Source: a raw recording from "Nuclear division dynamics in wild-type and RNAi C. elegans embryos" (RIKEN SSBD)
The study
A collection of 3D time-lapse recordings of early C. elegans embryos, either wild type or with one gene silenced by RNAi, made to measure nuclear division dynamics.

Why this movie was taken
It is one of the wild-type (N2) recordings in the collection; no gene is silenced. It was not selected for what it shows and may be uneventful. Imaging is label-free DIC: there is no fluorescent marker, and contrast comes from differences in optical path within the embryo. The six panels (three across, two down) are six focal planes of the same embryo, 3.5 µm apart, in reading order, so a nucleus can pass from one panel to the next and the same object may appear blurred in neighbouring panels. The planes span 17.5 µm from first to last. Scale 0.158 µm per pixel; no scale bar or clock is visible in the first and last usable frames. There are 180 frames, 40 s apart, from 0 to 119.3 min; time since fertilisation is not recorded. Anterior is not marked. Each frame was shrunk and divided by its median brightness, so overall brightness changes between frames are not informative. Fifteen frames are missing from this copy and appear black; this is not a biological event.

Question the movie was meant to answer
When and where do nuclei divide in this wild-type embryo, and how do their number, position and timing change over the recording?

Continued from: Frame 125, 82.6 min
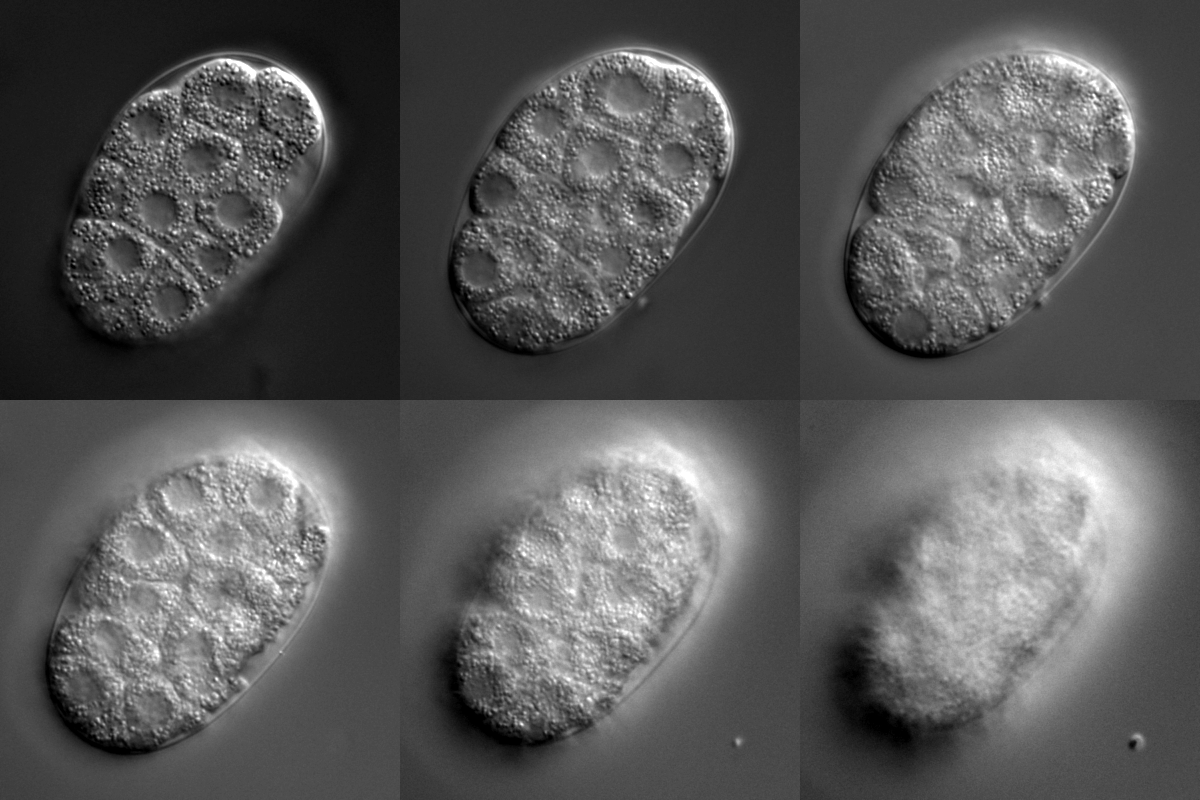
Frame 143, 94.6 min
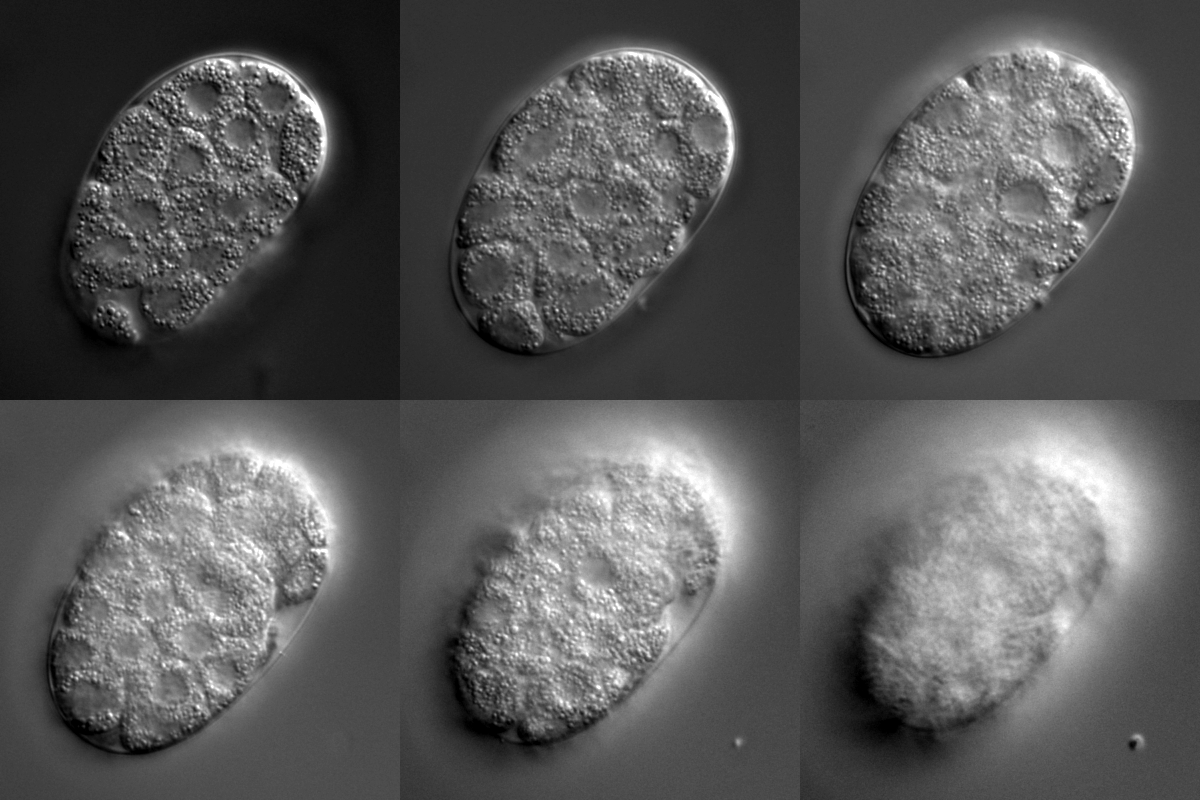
The embryo has reached about 28 cells as the C daughters divided, the E cells are moving inward, and the AB lineage is entering its next round. The large dorsal posterior nuclei lost their outlines at 85.3–86.6 min as their cells stretched. Clefts followed by 88.6 min, and small nuclei occupy that region now, fitting C daughters dividing about 24 min after C.

Two large, intact nuclei sit side by side in the third plane, fitting Ea and Ep in their prolonged interphase. Ea's has moved about 4–5 µm inward from the ventral surface since 82.6 min, while AB-lineage nuclei just above it kept their places, so this is not a roll of the whole embryo. A ventral space has opened beneath these cells, and from 90.6 min a cleft widened there beside a small posterior cell, probably P4. This fits the start of gastrulation, which begins at the 26-cell stage when myosin collects at the E cells' outer surface and they constrict it (PMC10081768); myosin is not visible here.

AB nuclei swelled through 88.6–90.6 min. Several have become soft or ragged clearings, and since 92.6 min a small rounded lobe has separated at the anterior tip, suggesting rounding or cleavage. Other discs persist, so the round is under way but not complete. It comes about 24 min after the last, so the AB cycle is lengthening.

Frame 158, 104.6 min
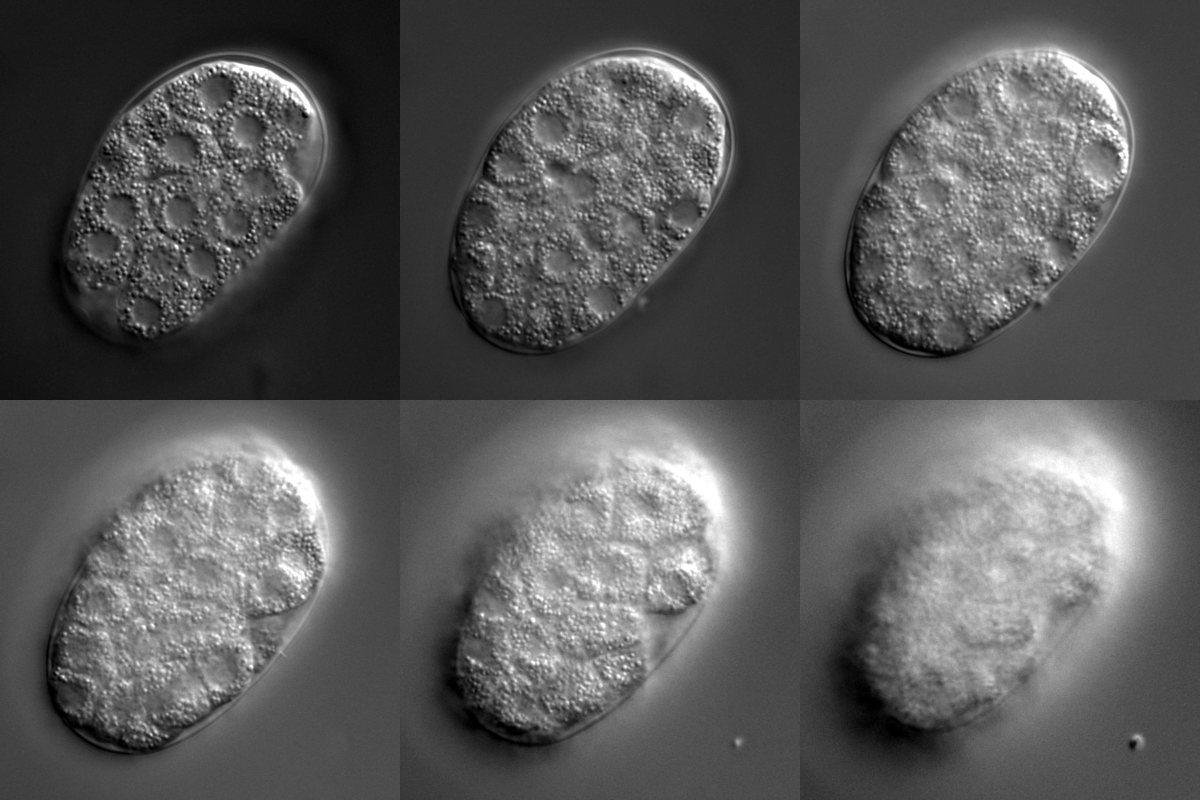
The AB lineage has completed another synchronous round and is back in interphase. If all 16 AB cells divided, the embryo now holds about 44 cells, or 46 if both E cells have also divided. The ragged anterior clearings gave way to small nuclei through 96–100 min. These have since become crisp, evenly spaced discs, about ten of them in the shallowest plane, and the rounded lobe at the anterior tip flattened back by about 98 min. Nuclei and cells are smaller than a round ago because cleavage divides a fixed volume.

The two E cells have probably entered mitosis after moving inside. Ea's large nucleus was crisp at 96.0 min, ragged at 96.6 min and a stretched, grainy clearing by 97.3 min, without a matching disc appearing in neighbouring planes; Ep's softened and lost its outline about 2–3 min later. That is some 38 min after E cleaved, against about 20 min for the MS daughters. Their daughters cannot be traced. A disc in the fifth plane that enlarged and then softened after 100 min is not an E nucleus, since it was present while both E nuclei lay in shallower planes.

The ventral cleft persists and is sharper beside the small posterior cell, while a fluid-filled notch opened in the shallowest plane from about 100 min. Neighbours have not yet sealed the surface the E cells left, although rounding cells could also shape this gap.

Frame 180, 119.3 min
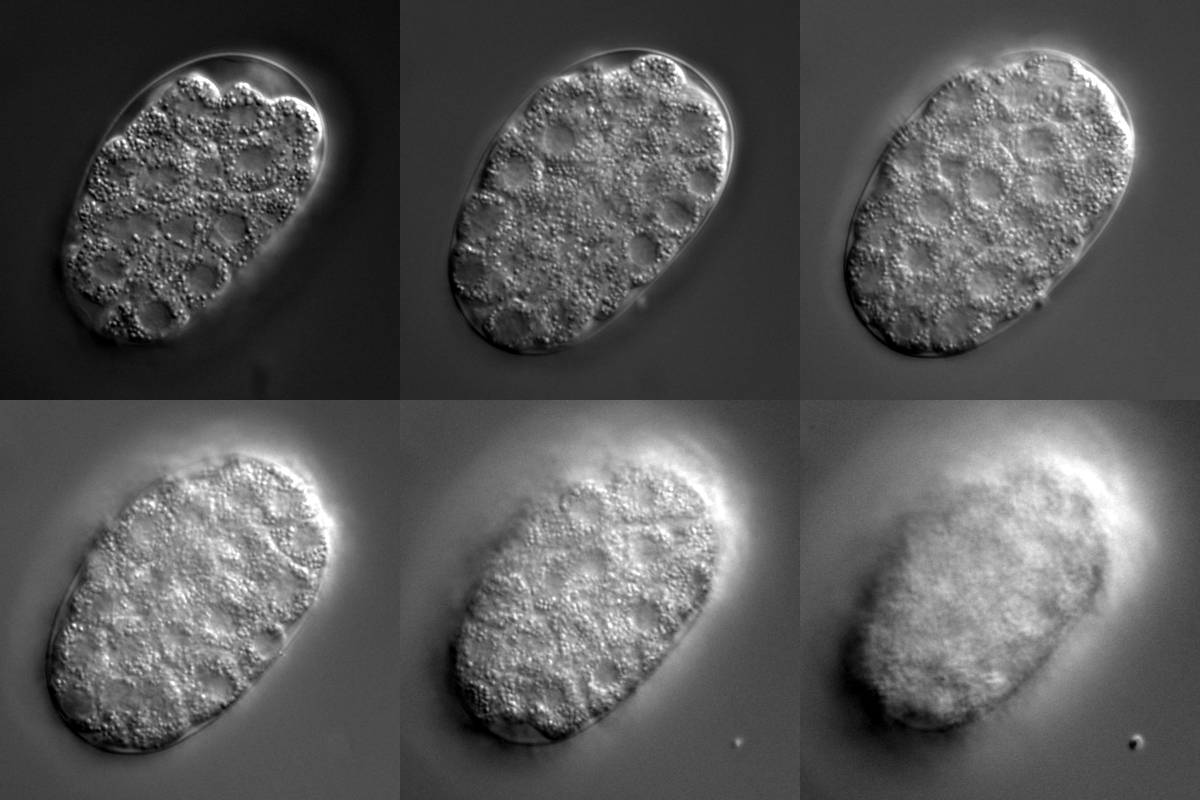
The ventral cleft has closed, and the AB lineage is beginning its next round. At 105.3–107.3 min two or three rounded lobes, separated by sharp clefts, bulged from the ventral surface in the deeper planes in front of the small posterior cell; they probably were descendants of MS dividing, about 25 min after the MS daughters cleaved. The cleft narrowed as they flattened, was nearly gone by 114.6 min and is no longer visible. Several large nuclei now lie in the interior of the third plane. This fits gastrulation, with neighbours sealing over ingressed E cells, but these nuclei cannot be traced to the E lineage, and flattening of rounded neighbours could by itself close the gap.

From about 108–110 min a fluid-filled gap grew at the posterior end in the shallow planes, probably as cells repacked and pulled away from the shell. A large nucleus beside it softened after 117 min, and a cleft now splits that surface into rounded lobes, suggesting mitosis in a C-lineage cell, about 30 min after the previous C round.

Most AB nuclei had enlarged as discs by 116 min. Since then several in the shallowest plane have become stretched or ragged, so sharp discs there have fallen from about ten to five to seven. This is about 25 min after the previous round began, but the recording ends before any AB division is completed.

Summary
The wild-type embryo divides a fixed volume into ever smaller cells, with polarity and cell contacts giving each lineage its own size, axis and clock. Egg and sperm pronuclei had met posteriorly at 0 min, centred by 2.0 min, and P0 cleaved unequally by about 8.6 min into AB and P1. AB divided at about 22 min and P1 about 2 min later, giving four cells. ABa and ABp divided with a left–right skew at about 34–37 min, EMS at about 40 min and P2 at about 43–44 min, making eight cells. AB-lineage rounds followed at about 50–53, 67–70 and 91–98 min. MS, E and C divided in that order between 57 and 65 min, P3 at 68–70 min, the MS daughters at 78–80 min and the C daughters at 85–89 min. The embryo reached about 26 cells by 82.6 min, 28 by 94.6 min and perhaps 44–46 by 104.6 min. Ea's nucleus moved inward from the ventral surface before it broke down at about 97 min, and the ventral cleft later closed, fitting gastrulation.

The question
The movie answers clearly through eight cells and well to about 28. Nuclei divide in lineage-specific waves: AB before P1 (19.3–24.7 min), the AB daughters before EMS and then P2 (33–44 min), and the AB granddaughters together (50–53 min). Frames at 29.3, 40.7 and 57.3 min show four, about seven and about twelve cells. Nuclei spread from one posterior pair to positions throughout the embryo, becoming smaller. Intervals between AB rounds, from envelope breakdown to envelope breakdown, lengthened from about 14 to 17, 17 and then 24 min. Germline cells were slowest among sisters: P3 entered mitosis about 23 min after its birth, its sister C after about 17 min. Later counts are estimates: nuclei overlap, the deepest plane is blurred and fifteen frames are missing. At 119.3 min many discs are visible and another AB round is starting, but most nuclei cannot be assigned to a lineage.

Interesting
First, AB cycles lengthened as cells shrank, and the divisions drifted apart between lineages. In other wild-type embryos, cycle length follows cell volume by a power law that is steeper in the C and P lineages than in AB and MS (PMC4309120). The replication checkpoint and unequal PLK-1, known to separate AB from P1 (PMC7859328), may contribute. I am confident of the trend, not the cause. Nuclear tracking with histone-GFP, with and without ATL-1/CHK-1 depletion, would test this.

Second, the AB nuclei rose about 4–6 µm between 26.7 and 29.3 min, before the skewed division at 36.0 min, while the EMS and P2 nuclei kept their depth. That argues against rolling of the whole embryo and for centring of the AB nuclei in their cells. The shift is clear, its mechanism uncertain. Membrane and microtubule markers would show whether nuclei or cells move.

Third, two large posterior nuclei, fitting Ea and Ep, stayed intact about 38 min after E divided, against about 20 min for the MS daughters. Ea's moved about 7 µm inward between roughly 78 and 96 min while nearby AB nuclei held still, and only then broke down. A prolonged E cycle may let the cells ingress before they divide. Confidence in the movement is good and in the identity moderate, because lineage was inferred from position in DIC. An end-3 reporter with NMY-2::GFP, or gad-1 RNAi, would test it.

